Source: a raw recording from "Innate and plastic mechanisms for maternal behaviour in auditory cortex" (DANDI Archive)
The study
Pups away from the nest emit ultrasonic distress calls. The authors imaged calcium in excitatory or inhibitory auditory cortex neurons of female mice, pup-naive or co-housed with a mother and litter, while playing pure tones, recorded pup calls, or calls morphed in tempo. They ask how much of the cortex's sensitivity to pup calls is innate, and how experience and oxytocin shape it.

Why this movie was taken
It samples excitatory neurons in the right auditory cortex of EV122, a C57BL/6 virgin female co-housed with a mother and litter, during calls with changed inter-syllable intervals. The session label includes 71b, listed as a prototypical call; the numbers after it are unexplained. Sound times are not stored. In vivo two-photon imaging, one grey panel; cells brighten as calcium rises (indicator not named). Raw rate 3.9 frames/s; the 58 s clip uses raw frames 432-665 of 1620, with a 7-frame (1.8 s) running mean and spatial smoothing, so brief events are blurred in time. Contrast is fixed; motion and bleaching are uncorrected; fine flicker is photon noise. Scale not recorded; the view may be rotated or mirrored. The clip was not chosen for its content and may be uneventful.

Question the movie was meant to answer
Do excitatory cells change in brightness during a session of tempo-morphed calls, and if so which, when and for how long?

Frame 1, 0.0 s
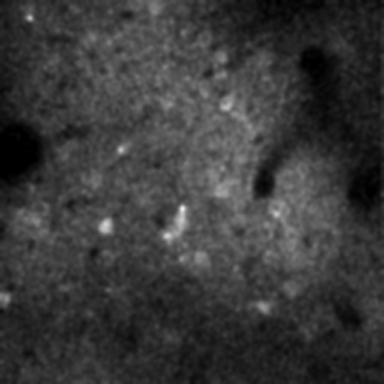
Excitatory neurons of the right auditory cortex fill this plane, embedded in neuropil, the felt of dendrites and axons that gives the diffuse grey glow. Dark round and elongated voids are probably blood vessels, which carry no indicator and shadow the tissue beneath. In such cells generally, sound-driven thalamic and local input causes spiking, voltage-gated channels admit calcium, and the indicator brightens within a fraction of a second, then fades over about a second or more as calcium is pumped out. Inhibition normally keeps firing sparse, so any one call may recruit few cells.

The experiment probes whether these neurons, in a virgin living with a mother and litter, respond to pup calls whose inter-syllable intervals have been altered. Elsewhere, co-housing and oxytocin are reported to strengthen pup-call responses, partly by readjusting inhibition.

At this moment most somata barely stand out from the neuropil, consistent with low resting calcium. A few are bright: a compact cell, an elongated structure nearby with a small body at its foot, and a soma beside what looks like a faint process. One frame cannot separate recent spiking from strong indicator expression, or from unhealthy, calcium-loaded cells; only a rise and decay would show activity.

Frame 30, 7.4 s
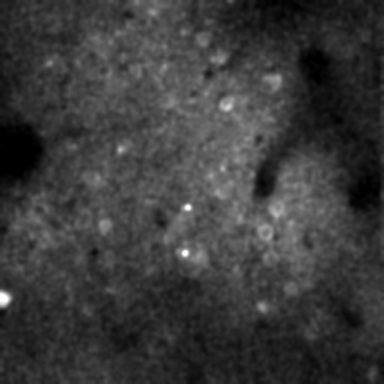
Different neurons and neurites load and clear calcium at different times, so activity here is sparse and staggered rather than a shared population burst. The elongated structure and its foot fade together over about 2-4 s, and the compact cell dims too. That answers the opening question for them: they were probably clearing calcium after firing, not simply expressing more indicator. Meanwhile a soma at the field's edge brightens within about 2 s and stays bright to the end, suggesting repeated spiking.

Two puncta, one at the elongated structure's tip and one beside a pair of somata, rise together from about 5 s, peak near 6 s and are dimming slightly by 7.4 s. They are too small for somata and are probably dendrites crossing the plane, perhaps of one neuron. A thin curved process flares for about 4 s, then disappears. Last, a soma appears as a ring, its nucleus excluding indicator, as another brightens near a vessel. Without sound times, none can be called a call response.

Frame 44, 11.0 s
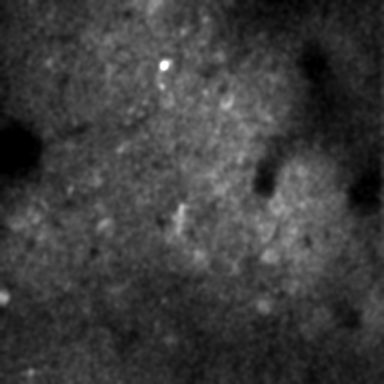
Firing stays staggered between cells, while the tissue keeps nearly the same depth, so this turnover probably reports calcium. The small dark voids beside somata and vessels, which carry no indicator and cannot respond to firing, persist throughout with only a slight sideways shift. Movement of a few micrometres could alter thin neurites but should change somata little, because they are about 10 µm across (PMC7318612).

The two puncta dim together between 7.4 and 9.2 s, having also risen together, as expected of dendrites of one neuron clearing calcium. As they fade, the elongated structure brightens again to a peak near 9.5-10.5 s, probably a second calcium entry into the process that cleared earlier.

The ring-shaped soma fades into the neuropil by about 9.7 s while another soma strengthens below it. A compact body with a beaded, tail-like process appears by 10.5 s and quickly becomes intense, probably a cell firing and filling its neurite with calcium. The edge soma falls to about half its level by 10-11 s, consistent with clearance. No shared burst of somata accompanies these changes.

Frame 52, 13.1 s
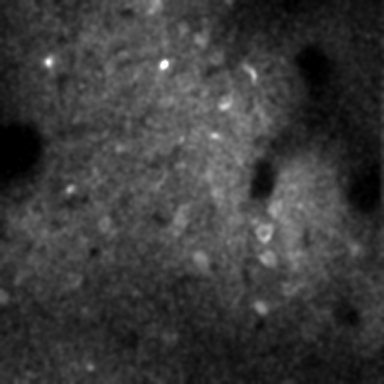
A few neurons and neurites brighten on a modest swell of the neuropil, so local input probably rose briefly without recruiting most cells. The neuropil, whose calcium signal sums activity in many axons and dendrites (PMC5519560), climbs from about 11 s to some 9% above its resting level near 11.8 s and is falling by 13.1 s. The ring-shaped soma, lost by 11.0 s, re-emerges in place by 11.8 s and stays, which fits a second calcium rise in that cell. The void beside the upper soma persists; only the large vessel's tip shifts slightly, so movement is probably small.

A curved process near the vessel strengthens from 12.0 s. It is not the curved process that flared near 4 s, which lay in a different part of the field.

Four puncta, probably neurites, rise together from about 11.3 s and peak near 12.0-12.8 s. The weaker ones have largely faded by 13.1 s while the two stronger persist, as if one input or one neuron loaded them together. A separate small bright body rises steadily from 11.8 s. The compact body stays intense but loses its beaded tail, perhaps because a thin neurite clears calcium sooner. No shared burst of somata accompanies it.

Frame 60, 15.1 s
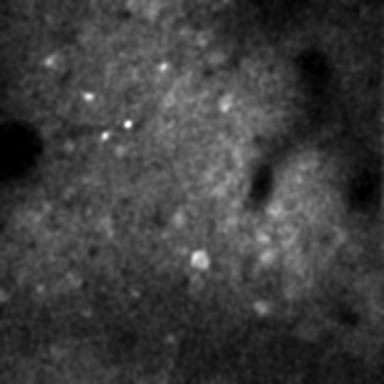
One soma below the field's centre gives the best candidate so far for a firing neuron. It stays in place while dim through 14.3 s, then brightens sharply by 14.8 s and further by 15.1 s, as expected if a spike burst admitted calcium. The running mean would stretch even a sudden onset into such a ramp. No decay is visible yet. A fainter body appears just below it at the same time and could be its neurite or a neighbour.

Three widely spaced new puncta emerge by 13.8 s and strengthen in near-perfect step, so they are probably neurites of one neuron, or of neurons sharing an input. They precede the soma's rise by about a second, so they need not belong to it. The ring-shaped soma loses its ring between 14.3 and 15.1 s and the curved process fades away, both as expected of calcium clearance. The neuropil swells again by about 9% near 14.8 s. The vessel's tip shifts slightly and small voids soften a little but persist, so a small movement may add to changes in thin processes. Most somata stay dim, so few cells are involved.

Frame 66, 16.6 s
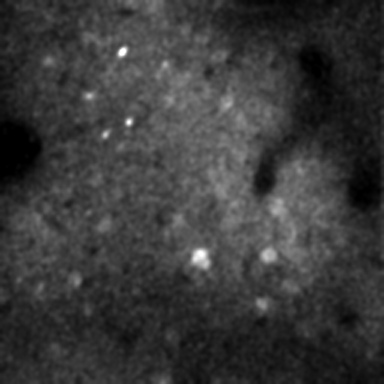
The soma below the field's centre probably holds a high calcium load, with further firing or slow indicator decay keeping it bright. It brightens a little more until about 16.1 s, then stays near that level through 16.6 s. A rise spread over roughly 1.8 s matches the running mean's width, so the onset may have been abrupt. The faint body beneath it fades meanwhile, so the two do not share one calcium time course. The soma remains the best firing candidate, since it keeps its place and outline while small calcium-free voids around it persist.

Other neurons follow their own time courses. The soma beside it becomes rounder and brighter, having strengthened slowly for several seconds, which suggests sustained or repeated firing. A new punctum, probably a neurite, emerges by 15.4 s and is intense by 16.1 s, while the three puncta that rose together dim together, probably clearing calcium. The tissue slides sideways slightly, too little to replace cells, although thin neurites could be affected. No population burst appears.

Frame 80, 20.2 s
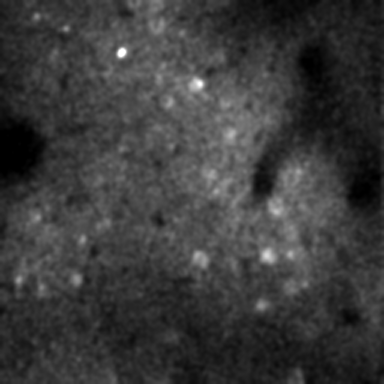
The soma below the field's centre now shows the decay that was missing, so it probably fired and is clearing calcium as pumps and exchangers outpace entry. It loses about half its rise by 17.9 s and keeps falling, to roughly a fifth by 20.2 s, still in place, while the bright soma beside it does not dim. That contrast strengthens the firing reading, because a shift in depth should affect both. A faint beaded, tail-like body appears beneath it by 17.9 s and is gone by 19.7 s, possibly its neurite carrying calcium for a shorter time.

Two neighbouring puncta fade together and are lost by 18.4 s. A third dims, briefly looks double, then regains its brightness by 19.7 s; the tissue slides sideways near 17.4 s, so that dip is less certain.

A compact cell body above the centre is faint at 19.7 s but intense by 20.2 s, a new firing candidate. The small void beside it keeps its contrast and its neighbours hardly change, so refocusing is unlikely. No population burst appears.

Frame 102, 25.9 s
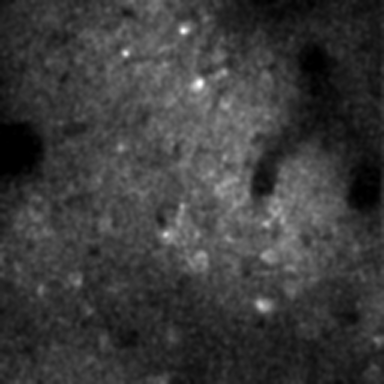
The compact cell above centre probably fired twice. It is bright through 21.2 s, almost lost by 23.0 s, back at 24.1 s and brightest by 24.8 s, before dimming slightly. Fall and return in place fit calcium clearance followed by a second spike burst. The neighbouring ring-like somata do not rise with it and the void beside it persists. The tissue slides sideways near 22-24 s, softening the detail, but by too little to remove a whole soma.

Between 25.1 and 25.9 s several cells and neurites begin to brighten together. An elongated process with a small bright foot, beaded structures beneath the vessel, a distant punctum and a lower soma all appear or strengthen, in the same places they occupied when dim. The small calcium-free voids, including the one beside the elongated process, hold their shape, so shared firing is a better explanation than a jump in depth. The soma below centre becomes ring-like as it stays dim, its calcium now near the resting level. One older punctum dims steadily until about 23 s, probably clearing calcium.

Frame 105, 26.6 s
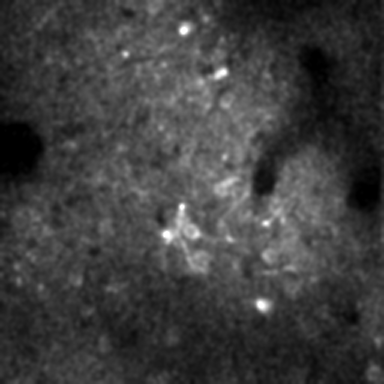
Excitatory neurons and neurites across the plane now brighten together in a population burst, so shared input has probably driven many of them within about a second. Around 27 of some 140 bright structures are near their own maximum, against about 5 at 25.1 s, and the neuropil rises by roughly a tenth, as expected when many axons and dendrites are active together (PMC5519560). The elongated process and its foot intensify, a ring-like soma with an indicator-free nucleus emerges beside them, and a thin process fills toward the next soma. The calcium-free voids stay in place, so the plane has not changed greatly. The large vessel's tip shifts slightly, so some movement may accompany the burst.

The compact cell above centre almost vanishes between 25.9 and 26.6 s as a short, thick body becomes intense on the other side of a persistent void. These are two separate cells, one clearing calcium as the other loads, so the exchange does not weaken the earlier evidence that the compact cell fired twice. The lower soma grows intense in step with the burst. Most other somata stay dim, so recruitment is partial.

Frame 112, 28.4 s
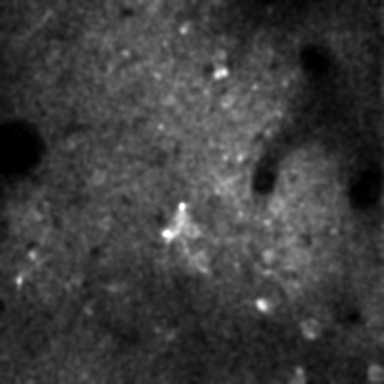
The population burst peaks near 27.1 s and then subsides, as firing slackens and the cells clear calcium at different rates. The neuropil falls from about 11% above rest to about 6%, and the number of bright structures drops from about 28 to 22. Fine processes beneath the vessel and an elongated cell body beside it fade from about 27.6 s, while small calcium-free voids nearby stay where they were.

Some neurons join late. A pair of bright bodies near the field's edge appears by 27.6 s and strengthens, and a ring-like soma emerges beyond the bright lower soma by 28.2 s. Their lag of about a second behind the first cells suggests that activity spread or that they received later input.

The local cluster now separates: the ring-like soma and thin process weaken, while the elongated process and its foot stay bright and look joined, perhaps as parts of one cell. Different clearance times are expected of different cells after a shared burst. The lower soma dims too, probably clearing part of its calcium.

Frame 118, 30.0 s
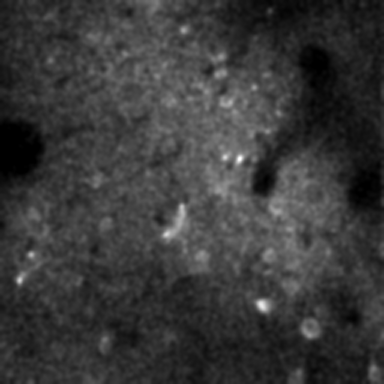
The population burst has ended, and most recruited neurons are clearing calcium. The neuropil is back at its resting level by about 29.7 s. The elongated process and its foot dim gradually into one smooth, curved strand, probably a single neurite, and the ring-like soma beside them is lost by about 29.2 s. Above centre, the short thick body fades while a separate small body next to it persists and strengthens slightly; neither is the compact cell that fired earlier. The void beside them is unchanged.

A smaller set of cells is active between bursts. Beyond the lower soma, another neuron sharpens into a clear ring around its indicator-free nucleus, peaking near 29.4 s, and a faint soma far from it emerges by about 30.0 s. Two puncta near the vessel, probably neurites, differ: one brightens by 28.9 s and stays bright, while its neighbour rises mainly after 29.4 s. Several fainter puncta beside the vessel flare near 29.3 s. This staggering fits local calcium entry into different processes. The lower soma dims to a trough near 29.7 s but stays bright.

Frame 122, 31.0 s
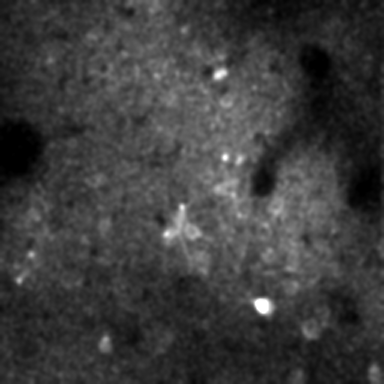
A second population burst begins, recruiting several of the neurons that brightened at 26.6 s. The neuropil starts rising after 30.2 s and is about 6% above rest by 31.0 s. Beside the elongated process, the ring-like soma with its indicator-free nucleus is faint at 30.5 s and distinct by 31.0 s, while the thin process below sharpens again toward the next soma. Above centre, a compact body next to a void turns intense after 30.5 s; it is the thick body of the first burst. Small calcium-free voids and the large vessel's tip hold their positions, so recurrence of the same cells points to shared firing rather than a return to an earlier depth. The ring-like neuron beyond the lower soma fades meanwhile, so recruitment differs between bursts.

The lower soma leads: it brightens in place from about 30.0 s, roughly half a second before its neighbours, and reaches the display ceiling by 31.0 s. It may have fired first, although the brightest cell would also be the first to show. No decay is visible yet.

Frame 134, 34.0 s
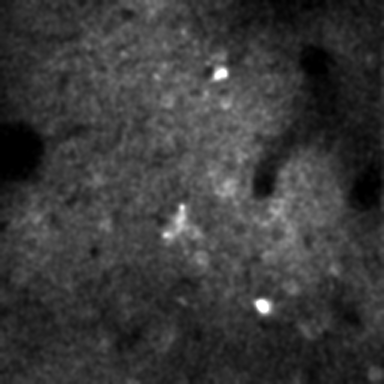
The second population burst peaks and decays. The neuropil reaches about 10% above rest near 31.7 s and is back at rest by about 34.3 s, while bright structures fall from about 27 to fewer than 10. The ring-like soma beside the elongated process shows a clear calcium transient: it brightens in place to a peak near 32.0-32.5 s, keeping its indicator-free nucleus, then fades almost into the neuropil by 34.0 s. The elongated process and its foot rise and dim with it, and the thin process below breaks up and is nearly lost, as expected if neighbours fired together and are clearing calcium. The calcium-free voids between them persist, so drift out of this depth is not needed to explain the losses.

The two puncta near the vessel dim by 32.5 s and are gone by 34.0 s; the pair near the field's edge and a small distant soma fade too. Against this, the compact body beside the void above centre and the lower soma stay bright, so they either keep firing or clear more slowly. The lower soma loses its side process, but it sits at the display ceiling, which would hide a partial decay.

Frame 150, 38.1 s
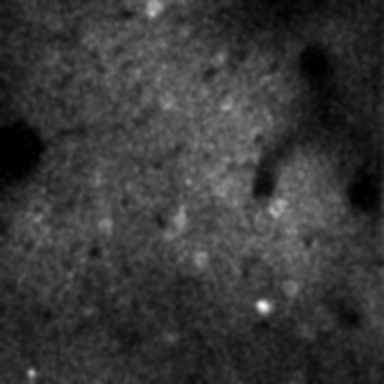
The network is quiet between bursts: the neuropil stays near rest, and the brightest cells finish clearing calcium. The compact body beside the void above centre dims steadily and is nearly lost by 36.9 s, and the elongated process and foot fade over the same seconds. The lower soma stays bright and dims visibly only after about 36 s, having been at the display ceiling before. These differing decay rates suggest separate firing histories. The small calcium-free voids near the process and vessel are the same ones seen earlier, which argues against drift.

Below the vessel tip, a soma emerges as a ring around its indicator-free nucleus by 35.3 s and persists. Two puncta beside it, probably neurites, flare together by 36.1 s and are largely gone by 37.4 s. A shared rise that brief fits calcium entering two dendrites of one neuron, though a slight movement could affect structures this thin. A distant punctum appears by 37.4 s. An edge soma, faintly visible before, brightens at 38.1 s, a new firing candidate without a decay. No population burst appears.

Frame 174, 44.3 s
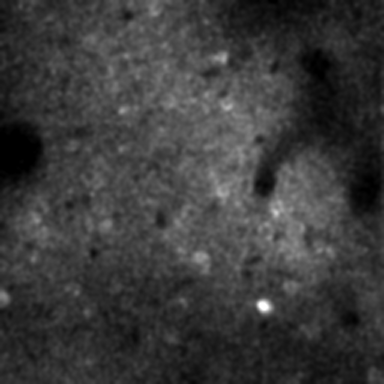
The soma at the field's edge that rose at 38.1 s now supplies its missing decay, so it probably fired a short spike burst and then cleared calcium. It peaks near 39.4 s and is back at its faint resting level by about 41 s, above half its height for only about 2 s, little longer than the running mean's width. It is faintly visible before and after, and the neuropil and small voids are steady, making this one of the cleanest transients so far.

Another edge soma, the one that stayed bright for most of the first 10 s, begins a second episode by 42.2 s, which suggests renewed firing in the same cell. The elongated process dissolves into neuropil by about 41 s, probably finishing its calcium clearance, and the neuron below the vessel tip loses its ring to become a small bright spot.

Two puncta, probably neurites, flare in turn near 39.4 and 40.7 s, the second fading over about 2 s; their different timing suggests different inputs. The lower soma brightens again until about 40-41 s and stays bright, ending the decline noted earlier, so it has probably fired further. No population burst appears.

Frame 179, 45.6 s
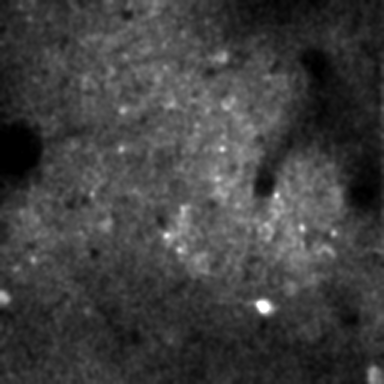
A third population burst begins, and this time neurites dominate it. About seven puncta emerge around the vessel and across the field's centre, a few by 44.8 s and the rest by 45.3 s, and most strengthen together through 45.6 s. The neuropil climbs from rest at 43.8 s to about 10% above it by 45.3 s, and bright structures rise from about 9 to more than 20. Synchronous calcium entry into many dendrites or axons fits best: the small calcium-free voids persist and the large vessel's tip does not move. Half-rise times spread over about a second, so activity is shared but not simultaneous.

The elongated process and its foot brighten again, as they did at 26.6 and 31.0 s, so the same local group is recruited. The lower soma broadens and regains a faint side process, consistent with more calcium in a cell already near the display ceiling. A soma in the far corner, barely visible at 44.3 s, brightens steadily; it was also bright during the earlier bursts. The soma below centre loses its compact outline in the brighter neuropil. Many other somata do not brighten, so recruitment is again partial.

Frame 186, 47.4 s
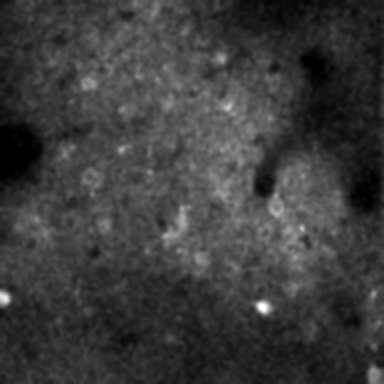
The third population burst peaks near 45.8 s and subsides, and most neurites that flared are clearing calcium. The neuropil falls from about 11% to 6% above rest by 47.4 s, and most puncta dim or vanish between about 46.1 and 47.4 s. Three near the vessel rise and fall in step, so they may belong to one neuron. The calcium-free voids near the vessel remain, so loss of the neurites does not require a shift in depth.

Several somata are visible as rings around indicator-free nuclei, two of them distinct by 46.6-46.8 s, as if some cell bodies reached their peak after the neurites. Below the vessel tip, one neuron regains the ring it lost around 41 s as the punctum touching it fades; that punctum may be its dendrite. The elongated process fuses with its foot into one bent strand, then dims, much as it did after the first burst. The lower soma stays bright but loses its side process again. The edge soma that was bright at the start of the movie keeps brightening as the burst fades, so its firing is not tied closely to the burst.

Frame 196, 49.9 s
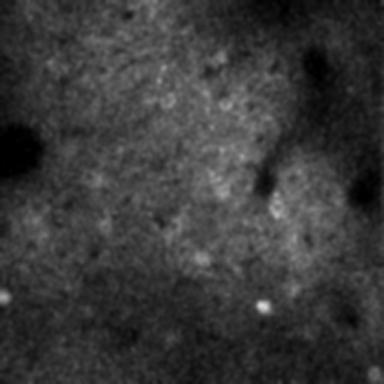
The network returns to rest after the third burst, and neurons across the field dim at their own rates. The neuropil reaches its resting level by about 48.9 s. The elongated process fades steadily into it, and one ring-like soma loses its outline while two others above centre emerge as rings around indicator-free nuclei. The edge soma, the lower soma and a corner soma all dim over these seconds, as expected when shared drive ends and calcium is cleared. Voids soften slightly toward 49.9 s, so a small loss of focus may add to the fading.

Three puncta near the vessel, the same ones that flared together at 45.6-46.1 s, flare together again: they rise by 47.9-48.6 s, peak near 48.6-49.2 s and are faint by 49.9 s. One touches the ring-like neuron below the vessel tip. Because they repeat in step while the neuropil is at rest, they are probably processes of a single neuron firing a second time. A soma beside one punctum brightens by 48.6 s and stays visible as that punctum fades, a firing candidate without a decay. No new population burst appears.

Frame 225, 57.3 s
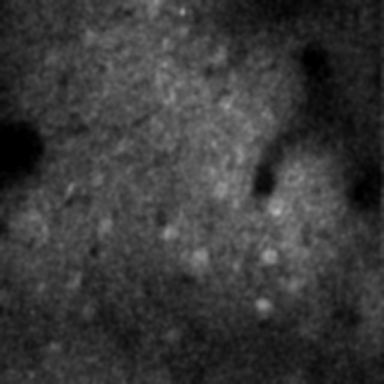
This is the quietest stretch of the clip, with few structures bright and the neuropil slightly below its usual resting level until about 56 s. One neuron between the ring-like cell below the vessel tip and the lower soma probably fires late. It is faintly visible from about 52 s, then brightens clearly between 56.1 and 57.3 s, while neither of those neighbours brightens with it. It is the soma that was bright beside the cell below centre around 15-25 s, so it may be active again. No decay is seen yet.

The edge and corner somata fade together by about 51-52 s as the network quietens. The lower soma dims over roughly 6 s, too slowly for clearance after one short burst, so its firing probably wanes. Small voids are slightly softer from about 50 s, so a small focus drift may add to all three.

Three puncta are bright at 53.8 and 54.8 s and gone by 56.1 s. They occupy the same places as the three that flared together at 13.8-17 s, which supports one neuron's neurites loading calcium twice. A punctum beside a small void, at the foot of the elongated process, peaks near 55.5 s and becomes broader and dimmer by 57.3 s. No population burst appears.

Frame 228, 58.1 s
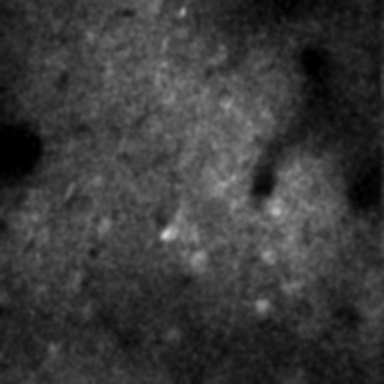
One neuron beside the small void brightens as the clip ends, probably from a new spike burst. The body at the foot of the elongated process, dim at 57.3 s, rises from 57.6 s and is intense on one side by 58.1 s, while a tapering process, probably a dendrite, becomes visible above it; calcium entering soma and neurite together would do this. The void beside it is still present and the neuropil is only about 2% above rest, so neither a large depth shift nor a population burst is indicated. Nearby, a soma by the vessel gives way to a thin oblique process and a ring-like soma beyond the vessel disappears, so a slight movement remains possible.

The late firing candidate between the ring-like cell and the lower soma dims after 57.6 s, as calcium clearance predicts, but too little of the decay is seen to confirm firing.

The clip ends quietly, after three partial population bursts and several single-cell transients. Without sound times, none of these changes can be assigned to a call.

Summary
Excitatory neurons in auditory cortex admit calcium when they spike, then pump it out; inhibition normally keeps such firing sparse. For much of this clip activity is indeed sparse and staggered, but three partial population bursts stand out, peaking near 27.1, 31.7 and 45.8 s. In each, the neuropil, which sums activity in many axons and dendrites (PMC5519560), rises by about a tenth for roughly 2-3 s, and some 24-28 of about 140 bright somata and neurites are near their own maximum, against about 4-9 just before the first and third bursts and 12-16 before the second. The elongated process and its foot brighten in all three. Many somata stay dim, so recruitment is partial.

The plane is nearly stable. Small calcium-free voids keep their places for all 58 s and sideways movement is slight. Detail softens a little near 14-25 and after 50 s, and the large vessel's tip shifts slightly near 12-15, 26-28 and 51-53 s. Movement of a few micrometres could change thin neurites, but should change somata little (PMC7318612). Most turnover is therefore probably calcium, not refocusing.

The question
Yes, cells change brightness, but this movie cannot show that tempo-morphed calls caused it. A soma below the field's centre is dim until 14.3 s, peaks near 16.1-16.4 s and has lost most of its rise by 20.2 s. A soma at the field's edge peaks near 39.4 s for about 2 s. Both fire outside the bursts. Another edge soma is bright from about 1 to 10 s and again from about 43 to 51 s. A compact cell above centre peaks at 20.5 and 24.8 s. The lower soma is bright from about 26 s, sits at the display ceiling for much of 31-47 s, so its peak cannot be timed, and dims after about 48 s. The running mean stretches every brief event. Without sound times, no cell or burst can be called responsive, unresponsive or tempo-selective.

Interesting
1. The three bursts recruit overlapping but not identical cells. Calls, arousal, movement or spontaneous network activity could drive them. Other recordings from this dataset, including one from a pup-naive female, also show brief neuropil rises, so the bursts are no sign of maternal experience by themselves. Confidence is good that they are shared calcium events, low for their cause. Sound times with running and pupil records would test it.

2. Puncta, probably neurites, flare in fixed groups that repeat: one trio at 13.8-17 and 53.8-54.8 s, another at 45.6-46.1 and 48.6-49.2 s. They may be processes of one neuron loading calcium together, or of several neurons sharing an input. Shared timing is secure; common origin is not. Fast volumetric imaging with sparse labelling would test this.

3. The lower soma stays bright for over 20 s and looks filled, whereas a neuron beyond it shows an indicator-free nucleus at 30.0 s. It could be firing persistently, loaded with calcium, or cut above or below its nucleus. It does dim again after 48 s, which argues against permanent calcium overload. Confidence is low. A z-stack, plus a calcium-independent second label, would separate these.

